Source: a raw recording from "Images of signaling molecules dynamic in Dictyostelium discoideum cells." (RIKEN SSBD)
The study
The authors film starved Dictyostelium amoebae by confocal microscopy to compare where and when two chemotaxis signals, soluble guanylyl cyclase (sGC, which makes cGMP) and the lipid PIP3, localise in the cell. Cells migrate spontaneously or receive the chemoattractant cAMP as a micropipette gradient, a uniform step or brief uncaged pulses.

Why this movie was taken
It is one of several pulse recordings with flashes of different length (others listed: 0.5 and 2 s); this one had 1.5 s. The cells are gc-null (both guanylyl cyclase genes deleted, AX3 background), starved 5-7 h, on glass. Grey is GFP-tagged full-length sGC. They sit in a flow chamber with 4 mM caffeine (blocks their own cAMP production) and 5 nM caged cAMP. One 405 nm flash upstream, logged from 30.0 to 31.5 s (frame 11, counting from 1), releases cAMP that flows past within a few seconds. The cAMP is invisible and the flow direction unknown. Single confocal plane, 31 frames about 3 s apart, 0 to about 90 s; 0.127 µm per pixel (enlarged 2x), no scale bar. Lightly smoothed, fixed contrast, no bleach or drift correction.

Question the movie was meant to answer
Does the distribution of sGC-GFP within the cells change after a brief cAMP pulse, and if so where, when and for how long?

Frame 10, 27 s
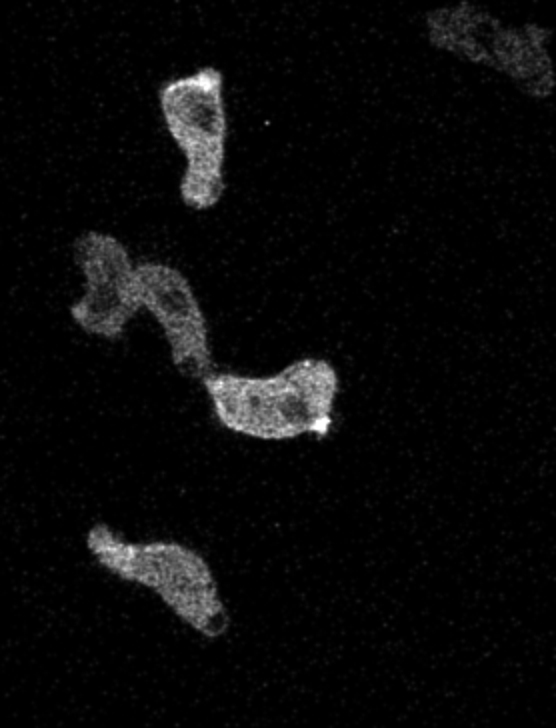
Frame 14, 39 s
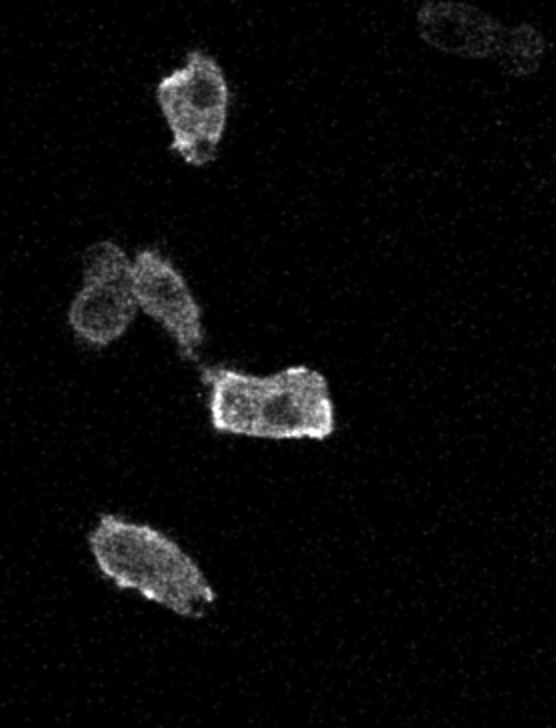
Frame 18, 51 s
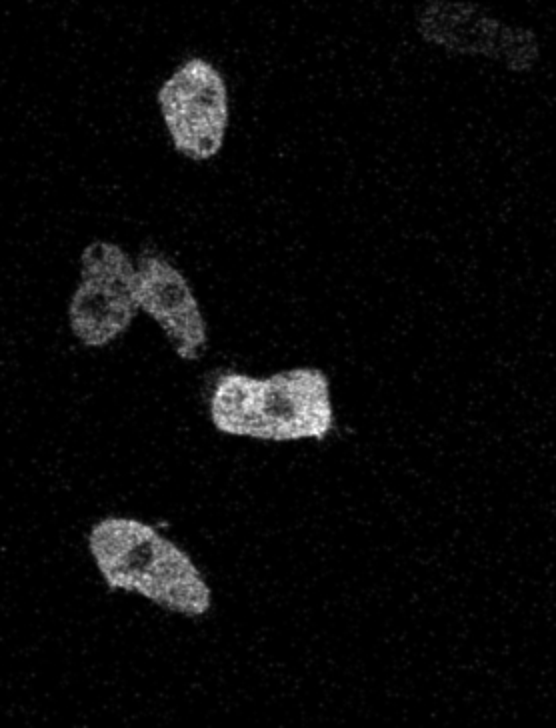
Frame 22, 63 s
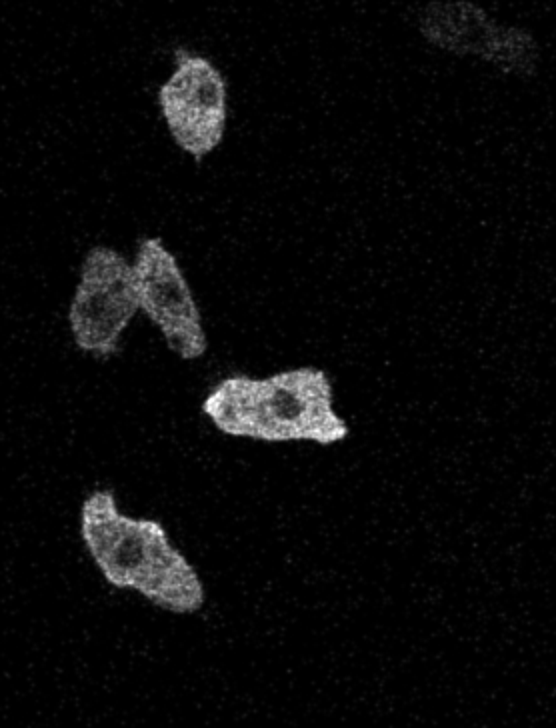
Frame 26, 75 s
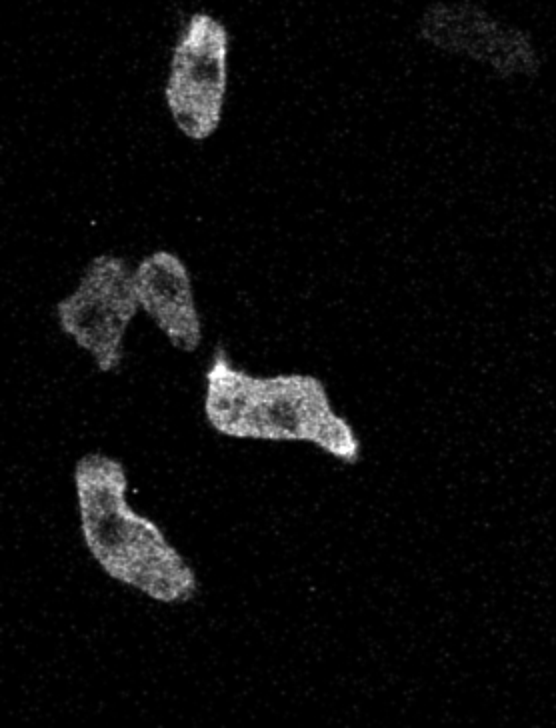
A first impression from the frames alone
Cells restart protrusion at the ends that were active before the pulse, despite an apparent reset. Seen: the brightest cell has an sGC spot at one corner at 27-33 s. That corner is strongest during the rim, looks ordinary at about 54 s, then regains a spot at 57 s and becomes a projection. The lowest cell's pseudopod at 60-75 s grows from the same end as at 24-30 s, and the bent cell extends again from its upper end. Inference: the pulse clears visible sGC patches but not the underlying polarity, so a hidden front memory (microtubule, myosin or membrane state) may survive. This goes against a complete reset. The brightest cell also gains a second front, so the memory is not exclusive.

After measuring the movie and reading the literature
Most amoebae resume at old ends after pulse
After a brief pulse of attractant stalled them, 8 of 10 measured amoebae pushed out again from about the same end as before (6 of the 8 whose front marker visibly responded), which may simply reflect that they stayed elongated with the same blunt end.

What could not be tested comes first: there are no unstimulated cells filmed long enough, no flow direction and no perturbation. The cause is therefore inferred, and persistence beyond that of undisturbed cells is not shown.

Starved Dictyostelium given a brief cAMP pulse nearly stop protruding from about 39-42 s, and most restart at 51-66 s, one at 81 s. The first reader said that new protrusions grow from the old ends. In the main movie this holds for 3 of 3 segmentable cells, at 6, 8 and 21 degrees; the slender cell agrees weakly by eye. Two details change. The brightest cell's corner remains the edge sGC maximum through 51 s, so its reset is incomplete. And its second front was active before the pulse, at 15-21 s.

Across four movies, 8 of 10 cells restart within 35 degrees of the old direction. Two do not, at 110 and 153 degrees. Of the 8 cells with a visible rim response, 6 return; the other two returning cells showed none, so they say nothing about surviving a reset. Swapping directions between cells of the same movie lowers agreement from 0.64 to 0.19 (p 0.004). Windows and thresholds matter: other windows give p up to 0.18, and stricter outlines flip the lowest cell and leave 6-7 of 10. At 24 s lag, directions across the pulse agree less than post-pulse pairs do (0.29 against 0.41); at 30-36 s they agree more.

The likely carrier is ordinary polarity. No cell is round at 54 s, and its blunt end then points to the restart in 8 of 10 cells and fails in the same two. Edge sGC at 48-54 s does not generally predict the site. A hidden mark is not needed, though unlabelled signals, myosin, microtubules, membrane state and adhesion remain untested.

Frame duplication, saturation and field jumps do not explain the result. A single plane can miss protrusions out of focus, and light smoothing and fixed contrast may blur weak residual patches.

The nearest paper opened, PMC7877599, already describes memory of pseudopod position and polarity lasting tens of seconds; PMC4272253 reports that polarity outlasts Ras activation after a wave. PMC7877599 proposes that a wave's cringe erases the axis. Here most cells keep it after a short pulse that did not round them, which limits that proposal without refuting it. The source paper was not found.

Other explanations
1. Residual local signal at the old front (about 10-15%). For: brightest cell only, corner maximal to 51 s. Against: weighted edge sGC at the future growth site is below the cell mean at 48-54 s in 8 of 10 cells. Unlabelled signals (Ras, actin, Scar/WAVE) are untested.
2. Shared external direction (about 10%). For: pre-pulse directions aligned, resultant 0.59, post 0.38. Against: within-movie swaps p 0.004. Flow direction unknown.
3. Chance (about 5%). For: small n, windows chosen after viewing; same half in 8 of 10 is p 0.055. Against: tight angles, p 0.0013 against uniform.
4. Curvature or adhesion pinning at ends: not excluded, overlaps with shape persistence.
5. Complete reset: true at most for the 2 of 10 that restart elsewhere.
6. Measurement: at higher thresholds the lowest cell's first bout flips, so the count falls to 6-7 of 10 within 35 deg; one plane can miss protrusions above or below focus.

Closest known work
Nearest, opened: PMC7877599 (passages). Dictyostelium keeps pseudopod position (full to about 28 s, then half-time 13 s) and a polarity axis (half-time 88 s, assigned to cGMP/GbpC/myosin). Same: restart at remembered places on this time scale. Differs: no pulse test in the passages read; it suggests that the cringe in a natural cAMP wave erases the axis. Left as new: only the restart angles after a brief pulse, 8 of 10 cells.
PMC4272253 (opened): movement continues after a wave without marked Ras activation. Same idea, different marker and stimulus; no restart angles in the passages read.
PMC3096608 (opened): global cAMP gives rim actin, rounding, repolarisation; nothing on old versus new front in the passages read.
PMC7465517 (opened): the same two memories, no pulse.
PMC6562445 (opened): not relevant.
Abstract only: PMC3310873 (memory model), PMC8479871 (curvature pins waves), PMC8595366 (polarised neutrophil rears resist inputs).

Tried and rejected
Automatic separation of slender and dim cells failed. The edge-cut D_low was left out of the main count; adding it gives 9 of 11. The dim 0.5 s cell could not be segmented. Residual edge sGC as a predictor of growth site: no. Edge-sGC profiles before and after: mixed, high in some cells, near zero or negative in others. Other windows: swap p 0.01, 0.02, 0.04, 0.05 and 0.18. Thresholds 45 and 60 flip the lowest cell.

